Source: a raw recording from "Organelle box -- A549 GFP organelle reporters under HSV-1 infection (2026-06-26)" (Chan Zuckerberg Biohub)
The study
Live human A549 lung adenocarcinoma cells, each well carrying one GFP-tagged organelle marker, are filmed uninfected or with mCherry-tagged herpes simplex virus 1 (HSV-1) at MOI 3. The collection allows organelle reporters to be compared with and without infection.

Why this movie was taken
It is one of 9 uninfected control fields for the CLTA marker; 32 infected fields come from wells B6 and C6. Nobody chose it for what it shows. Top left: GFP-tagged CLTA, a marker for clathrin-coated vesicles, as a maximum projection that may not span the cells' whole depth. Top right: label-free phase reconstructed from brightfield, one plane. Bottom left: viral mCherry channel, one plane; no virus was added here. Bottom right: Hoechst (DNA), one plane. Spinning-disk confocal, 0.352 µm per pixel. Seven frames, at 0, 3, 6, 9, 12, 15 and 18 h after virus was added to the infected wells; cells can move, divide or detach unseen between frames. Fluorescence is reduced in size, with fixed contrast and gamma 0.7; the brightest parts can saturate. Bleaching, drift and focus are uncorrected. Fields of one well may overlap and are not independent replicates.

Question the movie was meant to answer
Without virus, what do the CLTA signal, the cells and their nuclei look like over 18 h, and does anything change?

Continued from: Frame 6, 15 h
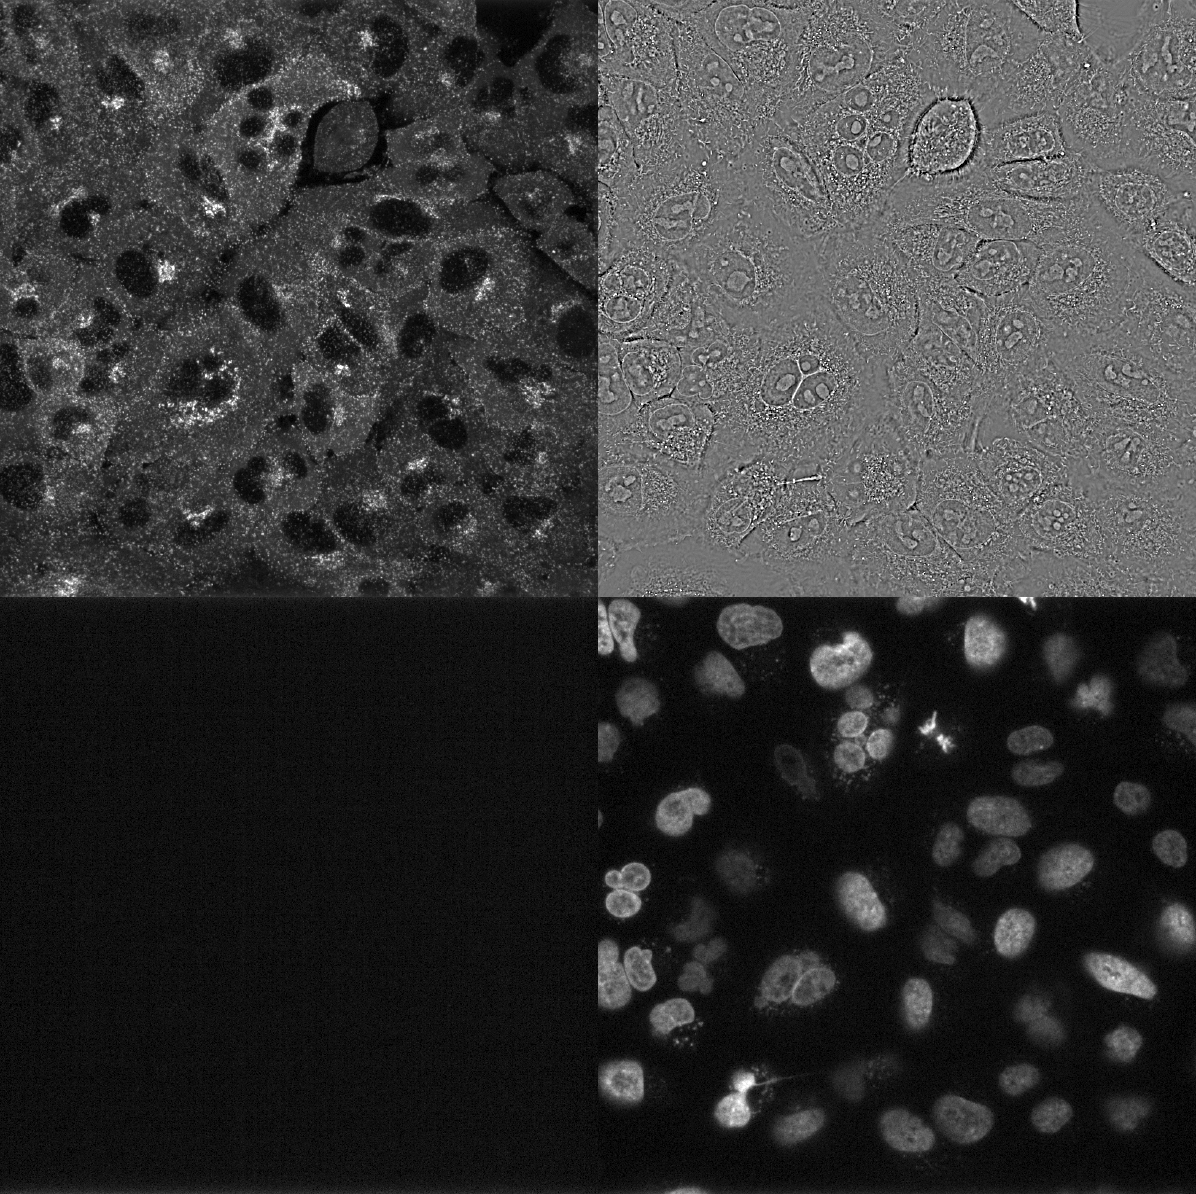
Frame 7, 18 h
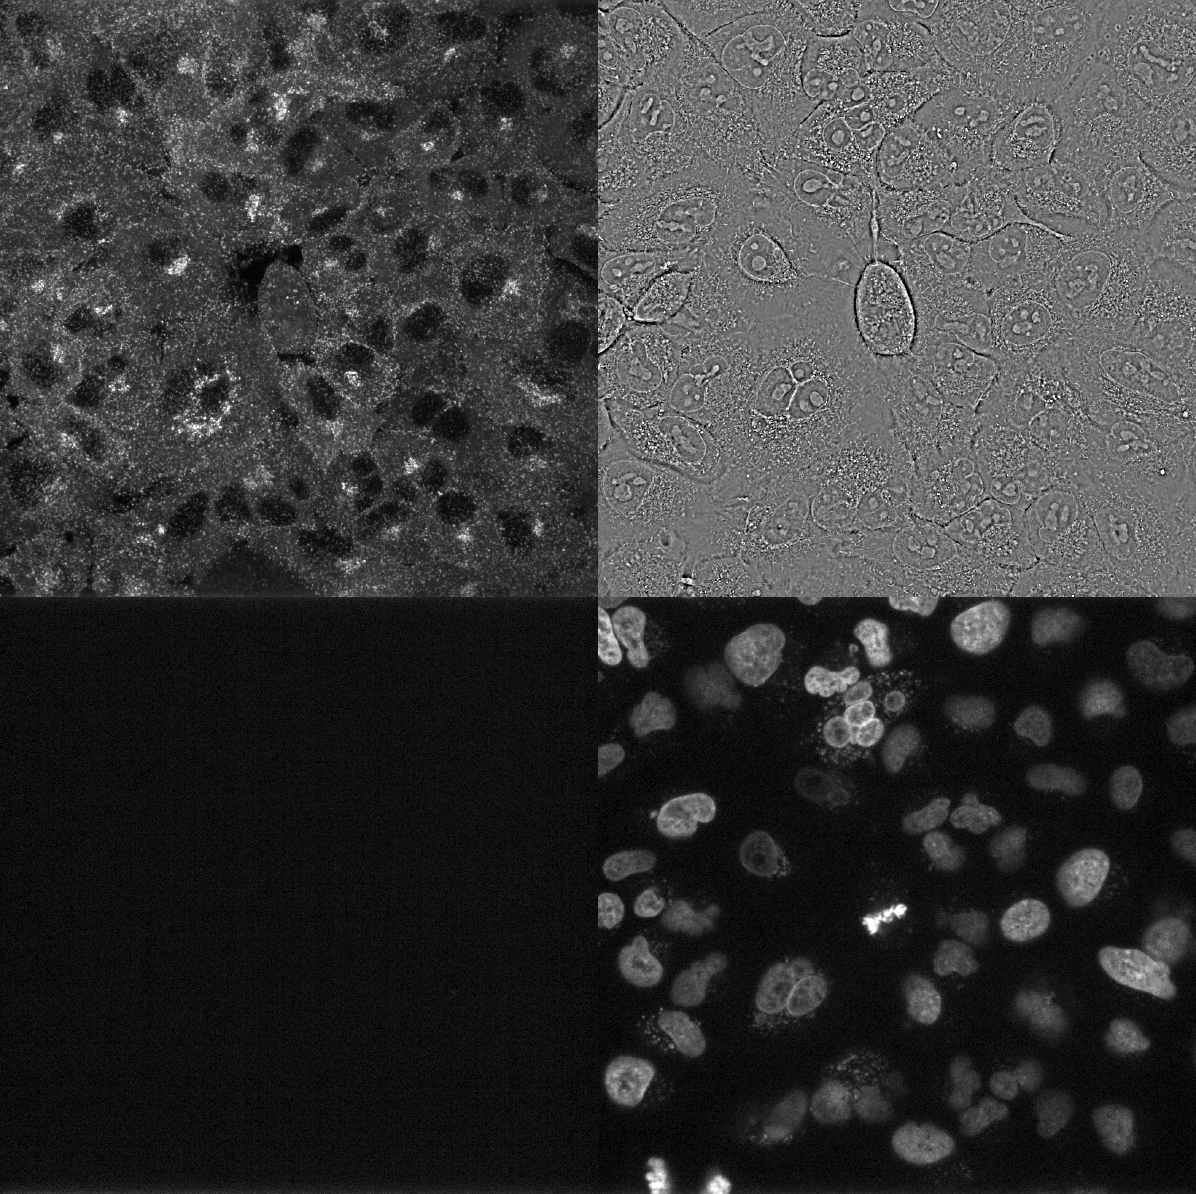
The uninfected sheet is still cycling as it closes. A new cell near the sheet's centre, where a large oval nucleus lay at 15 h, has rounded up, trailing retraction fibres. Its chromatin forms one bright, slightly ragged bar about 18 µm long, as expected for a metaphase plate seen edge-on. Its CLTA is mostly diffuse without a juxtanuclear cluster, repeating the earlier mitotic cell's pattern. Rounding has probably opened the small gap beside it, while the upper-right gap has filled.

The 15 h mitotic cell is gone; two nuclei flank its former place, supporting completed anaphase. At the lower edge, two condensed masses about 21 µm apart flank the former place of one large nucleus. A dark CLTA seam and a refractile spot, perhaps a midbody, lie between them, so this is probably telophase. Above the giant cell, two lobed nuclei and a small Hoechst body replace one notched nucleus, probably after imperfect segregation.

The Hoechst thread and the bright two-bodied nucleus at its end are no longer visible; the bridge may have broken, or that cell may have moved or died.

The giant and three-nucleus cells persist, and interphase cells keep punctate, juxtanuclear CLTA. With mCherry dark, this baseline changes mainly through division and migration.

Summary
These uninfected A549 cells keep their clathrin organization while migrating and dividing to close their sheet. CLTA sits in scattered puncta, probably surface coats and endosomes, in a cytosolic pool, and in a cluster beside the nucleus, probably trans-Golgi and recycling endosomes. This pattern persists in interphase cells throughout, although 3 h sampling cannot show coats forming or uncoating.

From 0 to 6 h, cells spread and migrated into open substrate, and CLTA-free area fell from about 16% to 2% of the field. From 9 to 12 h, single large nuclei gave way to smaller pairs, suggesting division between frames. At 15 h a cell was caught with two condensed chromatin masses, probably in anaphase, with a second, probably mitotic, rounded cell at the field edge. At 18 h another held a metaphase-like plate and a lower-edge pair was probably in telophase. The two fully visible rounded cells had mostly diffuse CLTA without a juxtanuclear cluster. By 18 h, nuclei were more numerous (roughly 44 to 66 by automated count, which splits some lobed nuclei), many were smaller, and the sheet was nearly closed. The giant and three-nucleus cells persisted without visible division. mCherry stayed dark.

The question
The movie answers this partly. Without virus, CLTA organization is qualitatively stable, with puncta and juxtanuclear clusters in interphase cells at every time point (compare 0, 9 and 18 h); detected puncta per cell area varied by only about 15%, without a trend. The cells do change: they close gaps (0 to 6 h), divide (15 and 18 h) and crowd. Two other control fields of the same well also closed their gaps and contained mitotic cells. Multinucleate, lobed and paired nuclei, rounding, and diffuse CLTA in rounded cells therefore all occur without infection and should not be scored as HSV-1 effects by themselves. One infected field, denser at the start, differed clearly by 12 to 18 h: mCherry rose, many cells rounded, gaps opened and chromatin moved to the nuclear rim. Small changes in CLTA brightness or puncta number remain unresolved, because focus probably shifted, especially around 6 h. Endocytic rate cannot be read, and these fields come from one control well.

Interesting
1. The giant and three-nucleus cells keep their nuclei grouped beside or around a shared CLTA cluster for 18 h. One microtubule centre may organize both Golgi and nuclei. The arrangement is clear; the mechanism is a guess. Centrosome and Golgi markers, with nocodazole treatment, would test it.

2. A Hoechst thread, faint at 3 h and sharp by 12 h, runs along a phase-visible process between two separated nuclei until 15 h, so it lasted at least 12 h. It is probably a chromatin bridge: the nuclei seem to have lain side by side at 0 h, and induced bridges elsewhere last a median of about 10 h (PMC7347108). The nucleus at one end grew bright and two-bodied, and by 18 h it and the thread were gone, so breakage, movement or cell death remain open. Lamin and BAF staining, a caspase reporter and 5-minute imaging would help.

3. Small extranuclear Hoechst specks surround several nuclei, and are more evident by 18 h here and in two other control fields of this well. They could be mitochondrial DNA, dye in lysosomes, chromatin fragments or mycoplasma; focus and crowding could exaggerate the increase. I am confident of the specks, but not of their identity. TFAM and LAMP1 staining, cGAS staining and mycoplasma PCR would discriminate.

